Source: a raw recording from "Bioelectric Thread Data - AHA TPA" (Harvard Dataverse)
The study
The authors make fibrin threads seeded with human iPSC-derived cardiomyocytes (WTC-GCaMP6f line), meant to carry excitation between pieces of heart tissue, and test them by optical mapping.

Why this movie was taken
It is one of repeated, non-independent trials on a single preparation at day 2 of coupling: two linear engineered heart tissues (upright bars) bridged by a thread (crossbar). Several trials share this caption; the file name identifies this one. The mould was rotated so that the tissue not paced earlier is stimulated, inferred to be now at left. Left panel: raw fluorescence of the voltage dye di-4-ANEPPS. Right panel: -dF/F, 0-5%, black-purple-orange-pale yellow; bright = depolarised. Trigger: 12 pulses at 1.5 Hz, first at 0.29 s, then every 0.667 s; a stimulus does not imply a response. 409 frames of 20 ms (averaged from 1 ms frames), 0-8.18 s, the whole recording. Change is against a running 2 s resting baseline, lightly smoothed and damped in dim areas. Motion is not corrected, so flicker at edges can be movement, and glow beside tissue scattered light. Use of a contraction blocker is not recorded. Scale unknown.

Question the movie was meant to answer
When one tissue is paced, where and when does depolarisation appear in the two tissues and the thread, and how does it relate to the stimuli?

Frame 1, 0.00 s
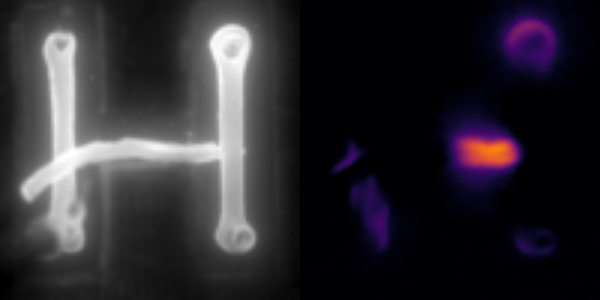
The preparation is two strips of human iPSC-derived cardiomyocytes, each held between two end posts, bridged by a fibrin thread seeded with the same kind of cells. In such tissue, sodium influx fires a cell, calcium current sustains a long plateau, and gap junctions pass current to resting neighbours. For excitation to cross the H, the thread's cells must therefore be excitable, connected to each other and coupled to each strip at the junctions. Pacing the strip inferred to be on the left will test whether two days of contact is enough. iPSC-derived cardiomyocytes also often beat by themselves, so timing against the pulses matters.

The first pulse is still 0.29 s away, yet the thread is already active: its segment beside the right strip is strongly depolarised, up to about the junction, while the rest of the thread and most of both strips are near baseline. No pulse in this recording can have caused it. It could be a spontaneous beat, or one left over from pacing before the recording began, and one frame cannot show whether it is beginning or fading. The sharp stop at the right strip suggests weak coupling there, or excitation that has not yet crossed. Fainter signal around the right strip's posts and in the lower left strip could be weak depolarisation or contraction moving the tissue.

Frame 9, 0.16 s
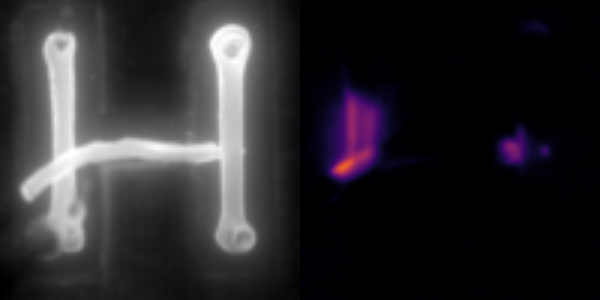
The thread segment beside the right strip is repolarising, so the opening frame caught the end of a beat already under way. Its signal shrinks toward the right junction over about 160 ms, leaving a weak remnant there. This gradual decline fits potassium currents ending the plateau as calcium current wanes. The cells nearest the junction recover last, as they would if a wave travelling toward the right strip reached them last. The right strip shows the first faint depolarisation, confined to its cells at the junction, so the beat may be starting to cross; glow from the thread's end could add to it.

Meanwhile a new action potential is starting in the left strip, still before the first pulse. Depolarisation appears where the thread crosses and climbs the strip over about 100 ms, then the thread's own cells at the crossing begin to fire strongly. A front that advances steadily through tissue is better explained by cell-to-cell conduction than by movement, which would flicker along edges. The mid-thread between the two active regions stays almost silent, so no wave visibly links them and this is a separate beat from the one fading at the far end.

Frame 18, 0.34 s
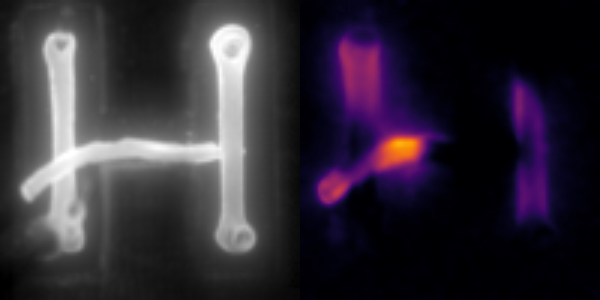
A wave of excitation is travelling outward from where the thread crosses the left strip. Cells ahead of it depolarise up the strip toward its upper post and along the thread both ways, toward its free end and the right strip. Cells at the crossing are repolarising behind it, as expected when potassium currents recover after an action potential. This ordered front and tail confirms a conducted action potential. The front covers only about a third of the bridge in 180 ms, probably reflecting weak gap-junctional coupling or immature sodium current. The left strip below the crossing shows little response.

The right strip now depolarises up and down from its junction, after the thread's earlier beat faded there. That beat therefore probably did cross.

Both waves predate the first pulse at 0.29 s, and no separate activation follows it yet. They could be spontaneous beats or the tail of pacing delivered before the recording began; two waves are too few to tell.

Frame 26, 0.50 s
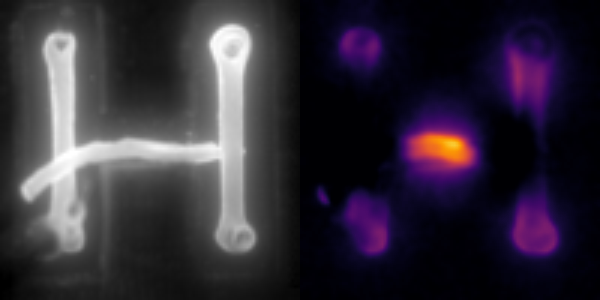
A self-propagating action potential is crossing the thread toward the right strip. Its front advances steadily to about two-thirds of the bridge, covering a third in 160 ms, while cells behind it repolarise. This moving band shows continuous, slow cell-to-cell conduction: sodium current at the front, potassium-driven recovery at the tail. It is approaching the segment that was active at 0.00 s, so that beat was probably an earlier wave along the same route, with the cells nearest the junction firing last.

The right strip strengthens my reading that the earlier beat crossed: its centre recovers while depolarisation separates toward the upper and lower posts. The left strip's upper wave likewise recedes into its post, and the thread's free end recovers.

The lower left strip begins to fire at about 0.40 s, some 110 ms after the pulse, starting at its post and reaching its upper part some 50-100 ms later. Its signal becomes about as strong as the right strip's. A front starting at the post, with no path leading to it from the crossing, is probably the paced response, although one pulse cannot prove it.

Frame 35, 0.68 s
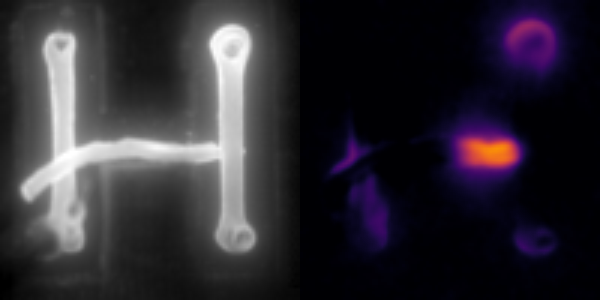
The thread's action potential has reached the right junction, but the right strip's middle has barely begun to respond. The front covers the last third of the bridge at the same slow, steady pace. The tail keeps pace with it, so the depolarised band shortens a little only because the front has run out of thread. This wave had left the crossing before the first pulse, so its arrival 390 ms after that pulse is not a paced latency. The right strip's previous response has meanwhile withdrawn into both posts, supporting an outward wave that runs out of tissue. Its middle has therefore had time to recover, so a failure here would probably reflect weak junctional current or residual refractoriness.

In the left strip, depolarisation has moved from the lower post toward the crossing, fading behind. From about 0.6 s the strip at the crossing begins to depolarise, as it did before the last wave, so the lower strip probably leads and the crossing follows. The whole H now looks almost exactly as it did at 0.00 s, nearly one pacing interval earlier. That match makes a paced rhythm already running before the recording at least as likely as spontaneous beating.

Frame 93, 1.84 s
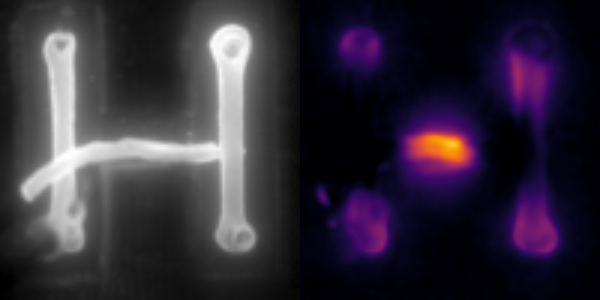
The preparation is conducting one wave per pulse, over the same route each time, and the paced strip is probably driving the other through the thread. The lower left strip brightens within about 0.2 s of the 1.62 s pulse, as it did after the first two. In the full cycle now visible, this depolarisation moves up to the crossing, then into the upper strip and along the thread both ways. After the thread's wave reaches the junction, the right strip fires from its middle outward, so the hand-off succeeds.

The pattern recurs about every 0.67 s, matching the stimulus interval. Pacing was probably already running before 0.29 s, because the earlier waves fit the same phase. A natural rate of 1.5 Hz is unlikely: in an unpaced recording from this series the thread beats irregularly, one to nearly four seconds apart.

Slow conduction takes about a second from lower left strip to right strip, longer than the pacing interval. Three successive waves therefore share the H at this moment: one in the lower left strip, one in the thread and upper left strip, and one in the right strip. Each finds recovered cells ahead, with little sign of weakening.

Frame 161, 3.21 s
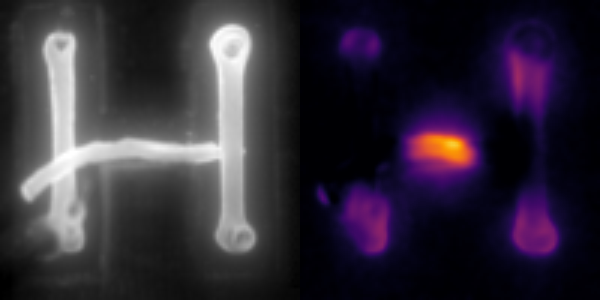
The H remains in a steady one-to-one rhythm: two pacing intervals after 1.84 s, the thread's depolarised band has nearly the same place and length, and both strips show nearly the same pattern. The band is only very slightly farther along although this frame falls about 35 ms later in the cycle, because each wave now reaches mid-thread some 10-15 ms later than the one before. The lag builds between the left strip and the thread: the strip still fires on time and the thread still takes about 0.43 s to cross. No beat-to-beat alternation is apparent. Transfer into the thread is thus tiring slightly, perhaps because its cells regain a little less sodium-channel availability each cycle.

The intervening cycle clarifies the hand-offs. The left strip above the crossing brightens clearly by 2.79 s, before the thread does so strongly at 2.87 s, supporting strip-to-thread transfer, although movement may contribute to the thread's bright edge. Around then, the previous wave exits the thread and the right strip fires outward from its junction. Its upper post recovers last, probably because that path is longer. This repeatable delay further favours entrainment over a coincident spontaneous rate.

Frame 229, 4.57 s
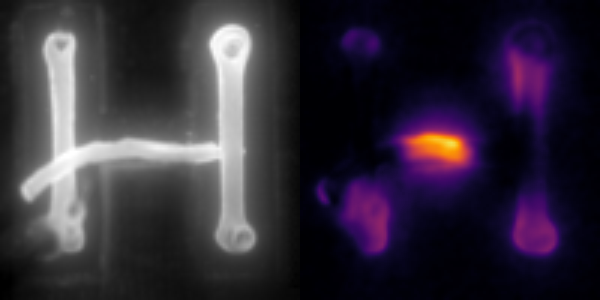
The H is still in one-to-one capture two pacing intervals later, with neither strip dropping a beat, but entry to the thread is slowing. The thread's depolarised band keeps its length and strength, yet sits very slightly behind its 3.21 s position although this frame is about 25 ms later in the cycle. The loss is progressive: from the strip just above the crossing to the thread beside it, the wave took about 0.14 s at the start of the recording and takes 0.21 s now. Travel along the thread still takes about 0.42 s, and the left strip still fires on time. In the rabbit atrioventricular node under fast pacing, the delay at the node's entrance likewise grows beat by beat while conduction within it stays nearly constant (PMC10154624).

The full beat shows where time is lost. The left strip above the crossing depolarises from about 4.05 s, but the thread lights strongly there only from 4.23 s and then conducts both ways. At the far end, the preceding wave reaches the junction near 4.05 s, yet the right strip's middle fires clearly only around 4.2 s. These waits probably reflect sparse gap junctions between the tissues and, at the right junction, a thin thread having to charge a larger strip. Both hand-offs still succeed.

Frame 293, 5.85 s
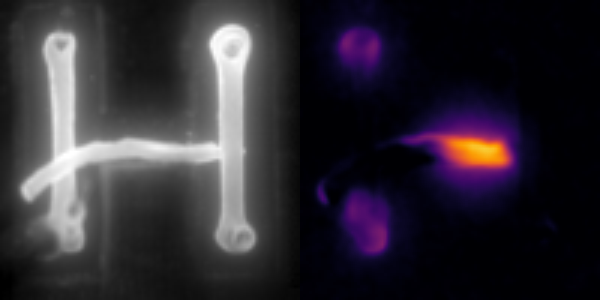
The thread has missed one beat and then recovered, so capture is no longer one-to-one beyond the left strip. From about 4.7 s the left strip fires on time above the crossing and its wave climbs to the upper post, but the thread's cells at the crossing give only a small deflection and no wave leaves it. At 5.17 s, a phase when its middle normally carries a wave, the thread is nearly silent, while the right strip is still responding to the wave seen at 4.57 s. The block therefore lies at strip-to-thread transfer.

The next beat crosses: the thread fires strongly by 5.51 s, about 90 ms after the strip above the crossing, against roughly 210 ms before the miss. It also travels faster, crossing the thread in about 0.35 s instead of 0.42 s. Lengthening delay, block and quick recovery resemble Wenckebach conduction, in which the first beat after the block crosses with a shorter delay. The rested thread cells probably regained more sodium-channel availability, which would hasten both their firing and their conduction. The right strip, lacking the missed input, is silent.

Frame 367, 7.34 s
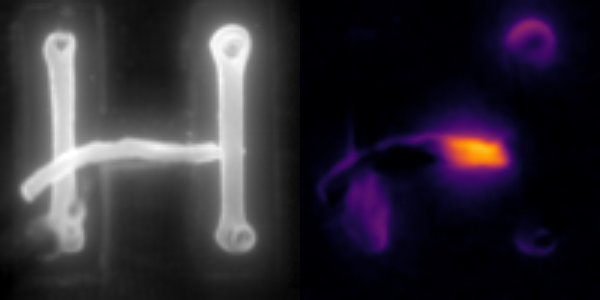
The H conducts each beat again in this interval, but the thread's gain after the missed beat has already faded, which strengthens the Wenckebach reading. The thread's depolarised band now sits almost where it did at 5.85 s. Counted from the pulse that probably started each wave, it gets there about 1.05 s after the pulse instead of 0.89 s. Most of this extra delay had appeared by the next wave, at 6.66 s, and roughly two frames more have been added since. A large first increment followed by a smaller one is typical of textbook Wenckebach cycles.

The left strip's upper end recovers at nearly the same time after the pulse as before, so the lag arises at entry to the thread and along it. Entry lengthens from about 0.09 to 0.18 s and travel from 0.35 to 0.42 s. Thread cells firing every 0.7 s or so probably regain less sodium-channel availability than after the pause.

The right strip resumes firing from its middle at about 6.0 s, roughly 1.06 s after its last response, and fires again by 6.92 s. Its wait at the junction lengthens too, from about 0.22 to 0.27 s. These posts were nearly recovered at 6.66 s but are still depolarised now, one interval later, so the delay is passed on.

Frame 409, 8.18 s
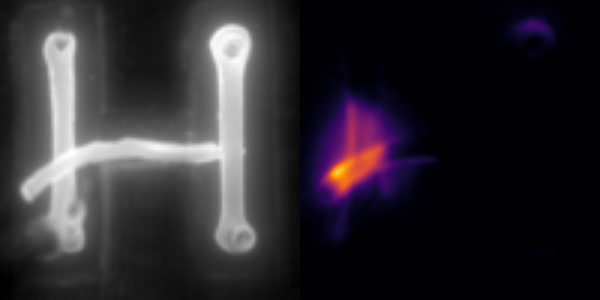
The thread has missed another beat. From about 7.45 s the left strip's wave climbs from the crossing, reaching the upper post by about 7.7 s and fading there by 7.9 s, but no wave enters the thread, apart from a thin edge signal that is probably movement. The strip again conducts past the crossing without needing the thread, so the block lies at strip-to-thread transfer. Thread cells there already looked repolarised, suggesting incomplete sodium-channel recovery or too little junctional current.

The thread's previous wave still reaches the right strip, which spreads outward from its middle at 7.62 s and reaches its posts by about 7.8-7.95 s. The next wave should have reached the right end of the thread by about 8.05 s, but the thread there and the strip's middle stay silent.

After the pause, the next left-strip wave excites the thread strongly toward both sides by 8.18 s, almost together with the strip above the crossing. Since the first miss, three beats have crossed before this fourth failed, a 4:3 Wenckebach cycle. The run before the first miss was longer, at least seven beats, so the ratio is not fixed. The last pulse came at 7.62 s, and the recording ends before this final wave crosses.

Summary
The H conducts as one excitable chain. Depolarisation rises from the lower left strip to the thread crossing, continues up that strip and enters the thread in both directions. The bridge carries it slowly to the right strip, which fires outward from its middle. Sodium current and gap junctions probably drive the front, and potassium-driven recovery follows.

Activity is under way before the first pulse, yet keeps the same phase afterwards, so pacing had probably already begun; unpaced, this kind of preparation beats irregularly, one to nearly four seconds apart. From 0.50 to 4.57 s the thread carries seven successive waves. Their entry lags a little more each beat, from about 0.14 to 0.21 s after the left strip, while travel along the thread stays near 0.42 s. The next wave is blocked at the crossing at about 4.75 s, leaving mid-thread silent near 5.2 s. The following wave enters with only about 0.09 s delay and crosses in 0.35 s, so mid-bridge waits about 1.16 s between beats, less than two pacing intervals. Two more waves cross with growing delay, then another is blocked at about 7.45 s while the left strip fires without the thread. The thread is firing again beside the crossing at 8.18 s. This is Wenckebach-like block with unequal runs, at least seven conducted beats and then three.

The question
The movie answers this well for route and timing, less well for cause. All 12 pulses are followed by lower-left firing 0.16–0.19 s later. The upper left strip follows about 0.28 s after that and never misses a beat. The thread then fires unless blocked, and the right strip responds from its middle to its posts about 1.0 to 1.65 s after the pulse that probably started the wave. It skips the beat the thread first missed; the second missed beat leaves its middle silent to the end.

Activity before 0.29 s and the unseen stimulus site keep causation inferred, though the fixed delay to every pulse is strong support. The wave at 8.18 s has an unknown outcome.

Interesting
The weakest link is entry to the thread. Delay grows, a beat fails, and the left strip keeps conducting. In rabbit atrioventricular node the entrance delay likewise grows before block while conduction inside stays stable (PMC10154624). This suggests limited junctional current or slow sodium-channel recovery in the thread. Three sister trials at the same rate also block, first on the same beat or one earlier, so it is reproducible, but later runs differ in length. I am fairly confident of the pattern, less of the mechanism. Test by stepping the pacing rate, modulating gap junctions and staining connexin-43 at the crossing.

Latency exceeds the pacing interval, so up to three waves share the H. Such a bridge could relay rhythm but would not synchronise the two tissues' contraction. I am fairly confident. Test by starting pacing from rest, with calibrated distances and a contraction blocker.

The thread's depolarisation lasts about 0.2 s at half height and is no longer after the first pause, although longer rest lengthens action potentials in human ventricular muscle (PMC7203420). Repolarisation here may be weakly rate-dependent, but confidence is low because of smoothing, the running baseline and possible motion. Test with S1–S2 restitution on unsmoothed 1 ms frames, or with microelectrodes.

